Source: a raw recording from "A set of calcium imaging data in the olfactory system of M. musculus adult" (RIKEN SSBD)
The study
The authors use two-photon imaging of GCaMP in living adult mice to compare activity in sensory neurons and mitral/tufted cells during nasal airflow and during odors at several dilutions.

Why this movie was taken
It is one trial of a concentration series with octylamine, 'Pna' (probably phenethylamine) and blank trials. Here the label 'Oca2700' is read as octylamine 1:2700, the weakest of the octylamine dilutions listed with it. The mouse is tracheotomized, with artificial sniffing at one cycle per 0.6 s (inferred). GCaMP3 reports calcium in mitral/tufted cells of the olfactory bulb, inferred to be dendrites in glomeruli. Both panels show the same 509 x 24 µm strip. Top: gray fluorescence. Bottom: dF/F against the mean of 48-53 s, blurred by 4 µm; black no change, red, yellow then white increasing, blue then cyan decreasing. Each frame averages 3 scans, 0.106 s apart, covering 48.0-69.8 s of a 73 s recording. Odor times were not recorded; onset is estimated at about 55 s from sampled trials in the series. Motion and bleaching are not corrected, and detector offset is not subtracted.

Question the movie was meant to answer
Does the calcium signal along the strip change around the odor period at this dilution and, if so, where, when and in which direction?

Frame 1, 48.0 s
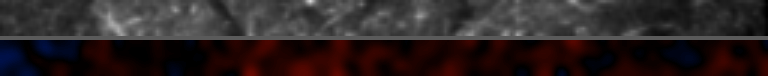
Mitral and tufted cells, the output neurons of the olfactory bulb, probably account for this strip: their apical dendrites branch into tufts inside glomeruli, where sensory axons expressing one type of odorant receptor converge. Sensory glutamate depolarizes the tufts, and calcium entering through receptors and voltage-gated channels brightens GCaMP3. In other work, periglomerular and short-axon cells inhibit both the sensory terminals and the tufts, so an odor can excite some glomeruli and suppress others. Airflow alone can also drive the pathway, since many sensory neurons respond to mechanical force. Artificial sniffing holds that drive steady while the trial asks whether very dilute octylamine, an amine, adds to it or reduces it.

The cells are now in their pre-odor state, about 7 s before the estimated onset. Resting GCaMP3 reveals fine bright processes and puncta in a diffuse neuropil, crossed by dark oblique gaps that are probably vessels or borders between glomeruli. Calcium signal sits slightly above the baseline mean through much of the middle and slightly below it at the dim end beside the bright branching patch. This frame belongs to the baseline window, so such weak, patchy departures probably reflect sniff-locked or spontaneous activity, slight tissue movement, early bleaching or noise, and no glomerulus stands out as strongly active.

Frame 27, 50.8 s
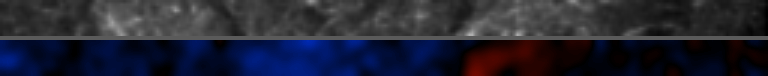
The mitral and tufted tufts pulse about once per inferred sniff, with no odor expected yet. Calcium signal in the branching patch and long middle stretch swings by up to about a tenth of its baseline every 0.60 s, peaking near 48.1, 48.7, 49.3, 49.9 and 50.5 s and falling between; the middle is now entering a trough. A blank trial of the same strip keeps the same rhythm. Airflow-driven sensory input is therefore the probable cause, since mechanosensation contributes to sniff-locked bulb activity in other work (PMC7378796).

The bright neuropil just beyond the second oblique gap follows this rhythm weakly and irregularly. It rises clearly around 48.8 s and again at 50.6 s, about 0.1 s after its neighbors peak, and is still raised now while the middle is low. The sharp boundary at that gap suggests two glomeruli or glomerular groups with separate inputs. The bright landmarks stay in place to within a fraction of a micrometer, although sniff-locked focus movement could contribute. These swings reverse within a third of a second, so a later odor response must outlast or exceed them.

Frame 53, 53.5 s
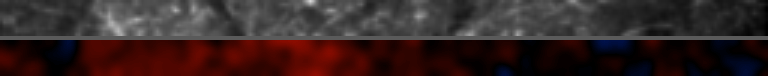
The mitral and tufted tufts keep pulsing around their pre-odor level, and the present rise is one more sniff pulse rather than the start of an odor response. Calcium signal across the branching patch and long middle stretch peaks near 51.1, 51.7, 52.3, 52.9 and now at 53.5 s, sinking below baseline between these peaks. The 0.6 s spacing matches the inferred sniff, and the pulses are of similar, modest size. Airflow-driven sensory input is therefore the probable cause, although sniff-locked tissue movement could look similar.

The patch and middle rise and fall almost together, as expected if one sniff drives both, with the middle at most a few hundredths of a second ahead. The neuropil beyond the second gap pulses less and mostly lies at or slightly below baseline; its troughs, as at 53.2-53.3 s, can put nearly the whole territory a few percent below baseline without any odor. It does not repeat its larger rises of 48.8 and 50.6 s, so those were probably irregular or spontaneous rather than tied to every inhalation.

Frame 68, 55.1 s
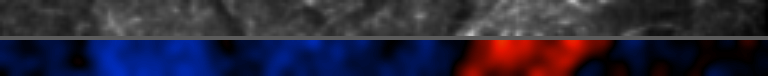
The mitral and tufted tufts beyond the second gap have probably begun to respond to octylamine. Their calcium signal is near baseline at 54.8 s, then jumps across the whole territory by 55.1 s, well above its earlier swings, and the raw GCaMP3 brightens while its puncta stay in place, so tissue movement is an unlikely cause. A rise this fast fits sensory axons releasing glutamate onto the tufts, followed by calcium entry. The sharp limits, at the gap and at the dimmer tissue beyond, strengthen the earlier idea of a separate glomerulus or glomerular group. The timing matches the estimated onset, but one frame cannot rule out an unusually strong sniff-locked or spontaneous burst.

The branching patch and, more weakly, the middle stretch drop below baseline at the same moment. Inhibition by periglomerular or short-axon cells could contribute. However, the patch was already low at 54.3-54.6 s, before recovering slightly at 54.8 s, so its ongoing cycle may explain part of this dip.

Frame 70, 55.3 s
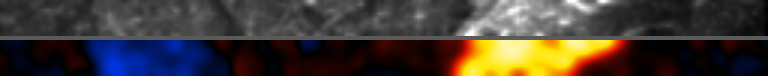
The mitral and tufted tufts beyond the second gap are now strongly excited, well beyond any pre-odor swing, which makes an octylamine response much more likely. Their calcium signal climbs steeply from 55.1 to 55.2 s, then more gradually to 55.3 s, all within half an inferred sniff. Sensory axons probably released a synchronized burst of glutamate in one inhalation, and GCaMP3's own lag may stretch the rise. Fine processes brighten throughout the territory while small round dark profiles, perhaps unlabelled cell bodies or vessels, stay dim and in place, further evidence against movement. The limits hold at the gap and the dim tissue beyond, as expected if one glomerulus or a related group receives the input.

The middle stretch returns to slightly above baseline, so its dip was probably ongoing cycling. The branching patch alone stays low, although its 0.6 s rhythm should have brought a peak at about this time and every earlier peak rose above baseline. The patch has therefore missed a pulse, which points to suppression starting as the neighbor is excited. Less sensory glutamate or local inhibition could cause it; one missed pulse is still thin evidence.

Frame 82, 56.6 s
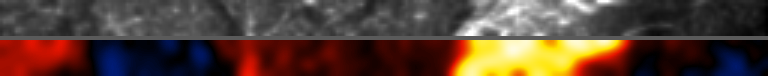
The mitral and tufted tufts beyond the second gap hold their excitation for more than a second, about two inferred sniffs, so a sustained octylamine response is now the best reading. Their calcium signal eases at 55.5 s and 56.1 s and recovers each time. This 0.6 s spacing fits renewed glutamate release with each inhalation, which GCaMP3's slow decay would partly smooth.

The dim end tissue beside the branching patch begins a weaker, slower rise: it flickers at 55.5-55.7 s, then stays raised from 55.9 s and reaches about 20% above baseline now. It may be a second glomerulus recruited by a less sensitive input, but the same tissue also rises in a blank trial, about half as far over this interval, so airflow may supply part of it.

Between them, the branching patch stays below baseline, and even its small pulses no longer reach it. No such shift occurs in the blank, so this suppression is probably odor-linked. Local inhibition is possible, but in other work suppressed mitral/tufted calcium nearly always came with less glutamate release (PMC8059884), so reduced sensory drive is at least as likely. The dip shrinks at 55.9 s and again now as the middle stretch rises, so sniff-linked cycling continues on top.

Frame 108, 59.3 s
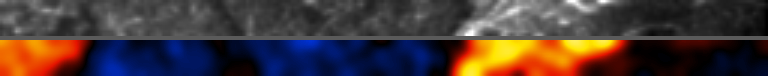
The mitral and tufted tufts in the dim end tissue are now clearly recruited, so octylamine probably excites a second glomerulus with a slower course. Their calcium signal grows gradually to 57.9 s, steps up by 58.4 s and then holds near 45% above baseline, well beyond the rise of up to 20% in a blank trial. Sensory neurons with lower affinity, or odor building up in the mucus over successive sniffs, could explain the delay.

The tufts beyond the second gap stay strongly excited and pulse every 0.6 s, but their peaks shrink from about 110% near 56 s to about 70% now. Partial adaptation of sensory axons or rising inhibition could explain this.

Suppression now extends weakly to the middle stretch. From 57.0 s its sniff pulses continue but ride on a lowered level, with troughs about 10% below baseline and peaks barely reaching it; in the blank its peaks stay above baseline. The branching patch remains lower still, and its pulses shrink to about half their pre-odor size. Less sensory glutamate per inhalation or lateral inhibition could cause this. Bleaching is a poor explanation, because the blank lacks the shift.

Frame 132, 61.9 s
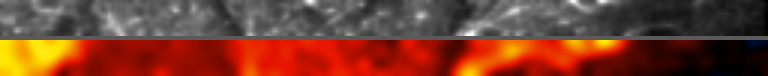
The mitral and tufted tufts of the branching patch, then of the middle stretch, now escape their suppression and become excited. Their sniff pulses creep upward and just reach or pass baseline by 60.1-60.7 s. The patch then jumps at 61.1-61.2 s, the middle follows more weakly at 61.3 s, and the middle overtakes it with a larger pulse at 61.9 s. Raw GCaMP3 brightens with its puncta in place, and a step near the first gap again hints at separate glomeruli.

The dim tissue at the far end of the strip also rises briefly at 61.1-61.3 s, 6.0 s after the first response. Three other odor trials show the same delay, and a blank trial has small rises of this tissue 6 s apart, so the odor was probably switched off at about 61 s. Rebound as suppression lifts, or falling odor concentration, could therefore cause the new excitation.

The other end tissue climbs to its highest level at 61.4 s, consistent with its slow course. The tufts beyond the second gap pulse strongly until 61.3 s, then reach only about half that height by 61.9 s, as expected if odor is leaving.

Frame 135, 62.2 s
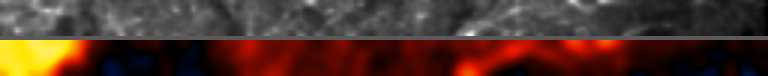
The mitral and tufted tufts of the middle stretch end their large pulse within half an inferred sniff. Their calcium signal holds to 62.0 s, then falls steeply and stays about 10% above baseline, whereas earlier troughs were at or below it. The branching patch falls further, to around baseline, keeping the step at the first gap. The fall resembles the pre-odor sniff swings in speed, so an inhalation-driven pulse of sensory glutamate, now on a raised level, is probable; inhibition could help to end it.

The end tissue rises until about 62.1 s while the middle and patch are already falling, then eases. Its peak follows theirs by nearly 0.2 s, although before the odor all three peaked together, as they do in a blank trial. The odor has therefore probably delayed its sniff-locked input. Sniff-locked tilt should have separated them before the odor too.

The tufts beyond the second gap weaken to a small fraction of their earlier response, with the remaining excitation concentrated along bright processes and the gap edge. Odor leaving the nose after its probable end at about 61 s is the simplest explanation, with adaptation possible.

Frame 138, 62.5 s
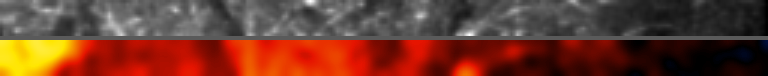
The mitral and tufted tufts of the middle stretch fire another burst of calcium entry. Their signal is modest at 62.2-62.3 s, then climbs steeply at 62.4 and 62.5 s, about 0.6 s after the burst at 61.9 s. That is one inferred sniff and the same rhythm the tufts kept before the odor, so sensory glutamate arriving with each inhalation is probable. What has changed is mainly the level beneath: each pulse now starts above baseline rather than below it, and a matching rise is absent from a blank trial. The branching patch rises with the middle from around baseline, and the step at the first gap persists. Raw GCaMP3 brightens with its puncta in place; sniff-locked focus movement could add to the swings, but not easily to the raised level.

The tufts beyond the second gap instead keep weakening, leaving one strong spot at the gap edge that movement could exaggerate. Odor clearing, adaptation or inhibition from active neighbors could explain the loss. The end tissue stays strongly excited, easing to 62.3-62.4 s and only starting to recover now, so it again lags the middle.

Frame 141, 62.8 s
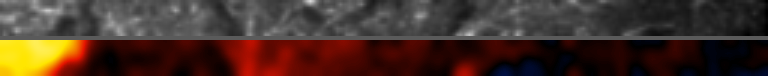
The mitral and tufted tufts of the middle stretch end their second large burst much like the first: calcium signal holds through 62.6 s, then falls by 62.8 s, leaving modest excitation strongest beside the first gap. Peaks and troughs each recur after about 0.6 s, so pulsed sensory glutamate, one pulse per inferred sniff, is now more likely. The branching patch begins falling earlier, by 62.6 s, and reaches nearly baseline. It probably belongs to a separate glomerulus with an input that is slightly earlier or weaker, though inhibition could contribute.

The end tissue pulses too, but later. It climbs through 62.6 s, peaks near 62.7 s when the patch has already fallen, and is declining by 62.8 s. This delay of nearly 0.2 s repeats the one at 62.1 s, so a glomerulus-specific latency is more likely than steady drive; such latency differences are known for glutamate input to these cells (PMC8059884).

The tufts beyond the second gap have almost lost their octylamine response, about 7.5 s after it began, with small areas below baseline from 62.7 s. Such areas also occurred before the odor, so they need not mean inhibition.

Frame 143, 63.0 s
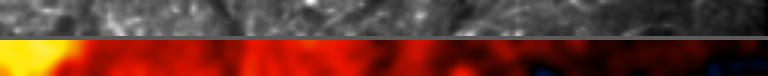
The mitral and tufted tufts of the middle stretch and branching patch begin a third burst of calcium entry, again about one inferred sniff after the last, so repeated inhalation-driven glutamate release is now the best reading. Their signal rises by 62.9 s and more steeply by 63.0 s, strongest just beyond the first gap. The patch climbs from nearly baseline to clear excitation, leaving only a faint step at the gap. Its earlier suppression has therefore probably lifted, although the patch still falls back between bursts.

The tufts beyond the second gap regain only slight signal, and most of their below-baseline areas shrink. Bleaching, which does not reverse this way, is therefore a poor explanation for those areas; weak sniff drive at about the pre-odor level fits better. The end tissue remains the most excited territory but dips to its pulse trough at 62.9 s and has barely begun to recover, while the patch is already near its peak. It therefore keeps its delay, which sniff-locked focus movement common to the whole strip would not produce.

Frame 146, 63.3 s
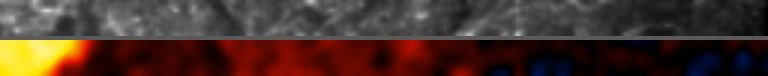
The mitral and tufted tufts of the middle stretch and branching patch complete a third sniff-length burst. Their calcium signal peaks around 63.1 s, declines at 63.2 s and is much lower by 63.3 s, so rise and fall again fit one inferred sniff. Sensory glutamate probably arrives as a brief pulse and then stops, perhaps with periglomerular inhibition hastening the end. As in earlier cycles, the patch drops further than the middle, restoring the step at the first gap, which supports separate glomeruli with different drive or inhibition. The patch now stops just above baseline, so its suppression has not returned.

The tufts beyond the second gap fall back to about baseline, and small below-baseline areas reappear, as expected if weak sniff drive persists at about its pre-odor level. The end tissue instead reaches the peak of its own pulse now, about 0.2 s after its neighbors peaked and as high as any in the last second. A later input to this glomerulus explains that better than movement of the whole strip.

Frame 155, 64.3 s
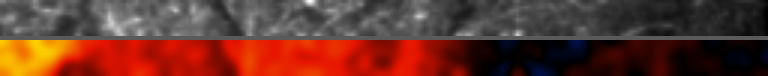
The mitral and tufted tufts of the middle stretch and branching patch fire two more calcium bursts, strong at 63.7 s and again now, so the one-per-inferred-sniff rhythm has held for five bursts. Each inhalation probably brings a synchronized pulse of sensory glutamate. Between bursts the patch sinks nearly to baseline while the middle stays modestly raised. Burst height has hardly changed since 62.5 s, which fits a steady raised state.

The end tissue keeps pulsing about 0.2 s after its neighbors, with a trough at 63.7 s, a weaker peak by 63.9 s and a deeper trough now. Both peak and trough are lower than in the previous cycle, so its excitation has begun to wane. Odor clearing from the mucus, which probably began at about 61 s, or adaptation of sensory axons could explain this. Its troughs coincide with neighbors' bursts because of the delay, so inhibition by them is not required.

The tufts beyond the second gap dip slightly below baseline at 64.0-64.1 s, then recover with the burst. The dip is no deeper than their pre-odor troughs, so ordinary sniff-linked cycling explains it.

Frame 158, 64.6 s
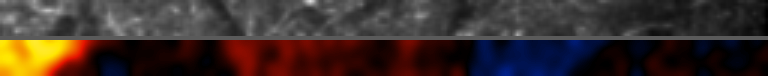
The mitral and tufted tufts beyond the second gap, the first to respond to octylamine, sink a few percent below baseline across most of their territory. Their calcium signal starts patchy at 64.3 s and falls steadily to 64.6 s, with limits at the gap and dimmer tissue much like those of the earlier excitation. The dip is no deeper or wider than their troughs at 53.2-53.3 s, before any odor, and a blank trial shows similar ones. This glomerulus or group has therefore probably returned to its resting sniff cycle, and no special inhibition need follow its response.

The fifth burst ends in its usual order: the branching patch falls by 64.4 s while the middle stretch holds, then the middle falls too. The patch reaches about baseline, with one small area below it, so its sniff pulse still does not carry through to the next.

The end tissue rises to a peak near 64.5 s, about 0.2 s after its neighbors, and stays strongly excited. This peak is again lower than the one before, so its drive is still waning. The repeated delay fits a later sniff-locked input; release from inhibition by the neighbors is not needed.

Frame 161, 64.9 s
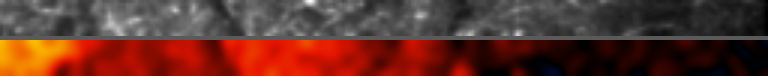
The mitral and tufted tufts of the middle stretch and branching patch fire a sixth burst of calcium entry, 0.6 s after the fifth, as expected if each inhalation delivers a pulse of sensory glutamate. The patch stirs first, rising just above baseline at 64.7 s while the middle is still quiet. Both then climb at 64.8 s, but by 64.9 s the middle is stronger and the step at the first gap returns, so their drive or inhibition probably still differs.

The tufts beyond the second gap stay slightly low through 64.7 s, then return to or just above baseline by 64.9 s. Their dip is therefore brief, an ordinary sniff-linked trough rather than lasting suppression or bleaching.

The end tissue falls at 64.7 s, before the middle's burst, so inhibition from that burst is a poor explanation. A later sniff-locked input fits better: the fall is simply the end of its own delayed pulse. Its trough at 64.8 s is the lowest in several sniffs, so its excitation continues to wane, although it remains the most excited territory.

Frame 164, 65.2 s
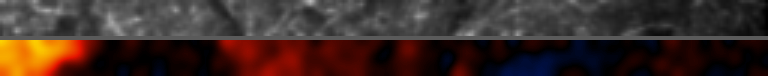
The mitral and tufted tufts of the middle stretch and branching patch end their sixth burst in the usual order. The patch loses calcium signal first, by 65.0 s, and reaches about baseline by 65.1-65.2 s, while the middle nearly holds its peak through 65.0 s before falling to modest excitation. Sensory glutamate probably stops reaching both between inhalations, with the patch receiving slightly earlier or weaker drive.

The tufts beyond the second gap slip back to about baseline, with only patches below it, about 0.6 s after their last low. This is shallower than the dip at 64.6 s and within their pre-odor range, so it shows a resting sniff cycle rather than suppression.

The end tissue climbs as its neighbors fall, peaking near 65.1 s and easing slightly by 65.2 s. The peak again follows the patch by about 0.2 s and is lower than the one before. A delayed sniff-locked input with waning drive explains both features; release from inhibition by those neighbors remains possible.

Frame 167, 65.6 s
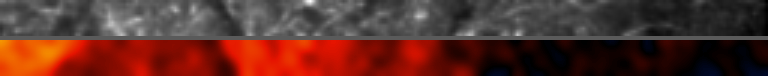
The mitral and tufted tufts of the middle stretch and branching patch fire a seventh burst of calcium entry, again about 0.6 s after the last, so sensory glutamate is still probably pulsing with each inhalation. The patch stirs first, as in the sixth burst, rising from about baseline at 65.4 s while the middle barely changes. Both climb steeply by 65.5 s, then the patch levels off as the middle strengthens at 65.6 s. Because the patch has also tended to fall first, a slightly earlier sniff phase, by a few hundredths of a second, fits it better than earlier inhibition alone, though its smaller peak still suggests weaker drive.

The end tissue loses signal by 65.4 s, before the middle's steep rise, and reaches its lowest trough since 58.3 s at 65.5 s before partly recovering. This again favors its delayed sniff phase over inhibition from that burst, and shows that its drive is clearly waning.

The tufts beyond the second gap stay near baseline, with patches below it through 65.4 s, then rise just above it, repeating a weak sniff cycle without renewed excitation.

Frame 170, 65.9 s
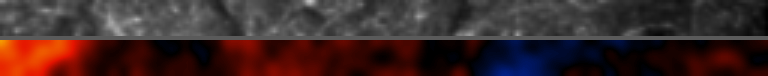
The mitral and tufted tufts of the middle stretch and branching patch end their seventh burst, again within one inferred sniff, so sensory glutamate probably still stops between inhalations. The patch loses calcium signal first, by 65.7 s, and reaches about baseline at 65.8 s. The middle falls more gradually to weak excitation at 65.9 s, which keeps an earlier sniff phase and weaker drive plausible for the patch.

The end tissue peaks at 65.7 s, about 0.6 s after its last peak and lower than it, then declines while its neighbors are still falling or low. Release from their inhibition should keep it rising, so its own delayed sniff phase is the better explanation, and the successive lower peaks fit odor clearing or adaptation.

The tufts beyond the second gap sink a few percent below baseline again, most deeply near the gap, while the dimmer tissue farther along rises slightly. Troughs of this depth occurred before the odor and in a blank trial, so this local swing probably belongs to the resting sniff cycle of one glomerulus. A uniform effect such as bleaching explains it poorly.

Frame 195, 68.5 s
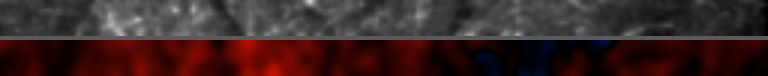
The mitral and tufted tufts lose most of their remaining excitation, the late-recruited end tissue most of all. Its calcium signal still pulses every 0.6 s about 0.2 s behind the patch, but successive peaks fall from about 42% above baseline at 66.3 s to 19% at 68.1 s, and its trough is near baseline now. Frames a whole sniff apart decline together, so this is more than the sniff cycle. Odor clearing from the mucus after its probable end at about 61 s, or adaptation of sensory axons, could explain it.

The middle stretch and branching patch keep the same rhythm, raised at 66.7 s and now, while the level beneath it sinks. Their peaks shrink and their troughs reach or pass below baseline at 67.7 s and again at 68.2 s. These troughs are no deeper than those before the odor, so a fading elevation explains them better than renewed suppression, with slight bleaching possible.

The tufts beyond the second gap rise weakly at 66.7-67.4 s and sink again at 67.6-68.2 s, within their pre-odor range and without renewed excitation.

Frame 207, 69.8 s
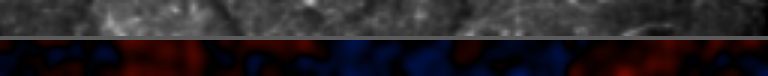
The mitral and tufted tufts have largely lost their odor-period excitation and are back to sniff-sized swings around baseline. The branching patch and much of the middle stretch fall below baseline at 68.7-68.9 s, partly recover by 69.1 s, then sink again at 69.4 s, about one inferred sniff later. Peaks no longer reach the earlier bursts and troughs match those before the odor, so airflow-driven glutamate probably continues after the odor drive has gone.

The end tissue rebounds at 68.7 s, so its near-baseline level at 68.5 s was a sniff trough. Its smaller peak at about 69.3 s again follows the patch by nearly 0.2 s before it settles around baseline, so its delayed phase outlasts most of the response.

The tufts beyond the second gap stay slightly below baseline until a patchy recovery now. The depth is within their pre-odor range, and a blank trial ends similarly, so slight bleaching or the resting cycle suffices. Overall, weak octylamine probably excited this territory early and for about six seconds, suppressed the patch and then the middle, recruited the end tissue later and longer, and left the patch and middle raised after the odor's probable end; unrecorded odor times keep this an inference.

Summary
Mitral and tufted cells receive sensory glutamate in glomeruli, where local interneurons can inhibit both them and the sensory terminals. GCaMP3 reports the resulting calcium in what are probably their dendritic tufts. From 48.0 to 54.8 s, the tufts pulsed every 0.60 s around baseline, probably with airflow-driven input. At 55.1 s, tufts beyond the second gap became strongly excited; they pulsed with each sniff until 61.3 s, then faded to about baseline by 62.8 s. The branching patch meanwhile fell below baseline with smaller pulses, joined weakly by the middle stretch from 57 s. The dim end tissue rose weakly from 55.9 s, strongly by 58.4 s, peaked at 61.4-63.3 s and then declined. At about 61 s the odor probably ended: the patch turned positive, then the middle, and both kept their sniff pulses on a raised level that peaked at 62-64 s and faded by 69 s. The end tissue, in step with the patch before the odor, pulsed nearly 0.2 s later during and after it. By 69.8 s, only sniff-sized deviations remained. Different sensory input, odor clearance, adaptation and possibly inhibition shaped these courses.

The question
Yes for the large changes; their cause remains an inference. The territory beyond the second gap increases first (55.1-55.3 s, still strong at 56.6 s), and the end tissue later and longer (strong 58.4-65 s). The patch decreases first (from 55.3 s), then the middle slightly (57-59.4 s), before both rise (from 61.1 and 61.3 s, largest from 61.9 s). A blank trial of the same strip shows the sniff pulses, a small rise of the end tissue and slow dimming, but none of these large changes. Stronger octylamine (1:300, 1:100) excites the middle and end tissue strongly within about 2 s of the first response, which supports an odor cause. Odor times are unrecorded and only one trial at this dilution was examined. Changes of a few percent, including the late dips beyond the second gap, are no larger than the swings before the odor.

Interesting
1. The patch and middle pass from suppression to excitation about 6 s after the first response, when the odor probably ended. The far end of the strip rises briefly then, and three other odor trials show the same delay. Rebound from inhibition or falling odor concentration could explain it. The sequence is clear; its cause is uncertain. In other work, suppressed mitral/tufted calcium mostly mirrors reduced glutamate (PMC8059884). Recording valve times, varying odor duration and imaging sensory terminals would separate these.

2. The end tissue's sniff pulses shift from being in step with the patch to lagging it by 0.17-0.21 s, so it peaks as its neighbors fall (62.1, 64.5, 65.1 s). The blank shows no shift. This suggests that odor changes the timing of its input, and argues against inhibition by neighbors' bursts or fixed sniff-locked tilt. Confidence is fairly high for the shift, moderate for its cause. A recorded airflow trace, faster imaging, and changing sniff rate or pausing airflow would test it.

3. The "bursts" of the patch and middle after 61.9 s are largely the pre-odor sniff rhythm on a raised level: the patch's swings hardly grow and the middle's grow by about half. The odor may therefore change sustained calcium more than the pulse each inhalation adds. Confidence is moderate, since GCaMP3 is nonlinear and slow. Voltage or glutamate imaging with blank trials interleaved would show whether drive per sniff changes.

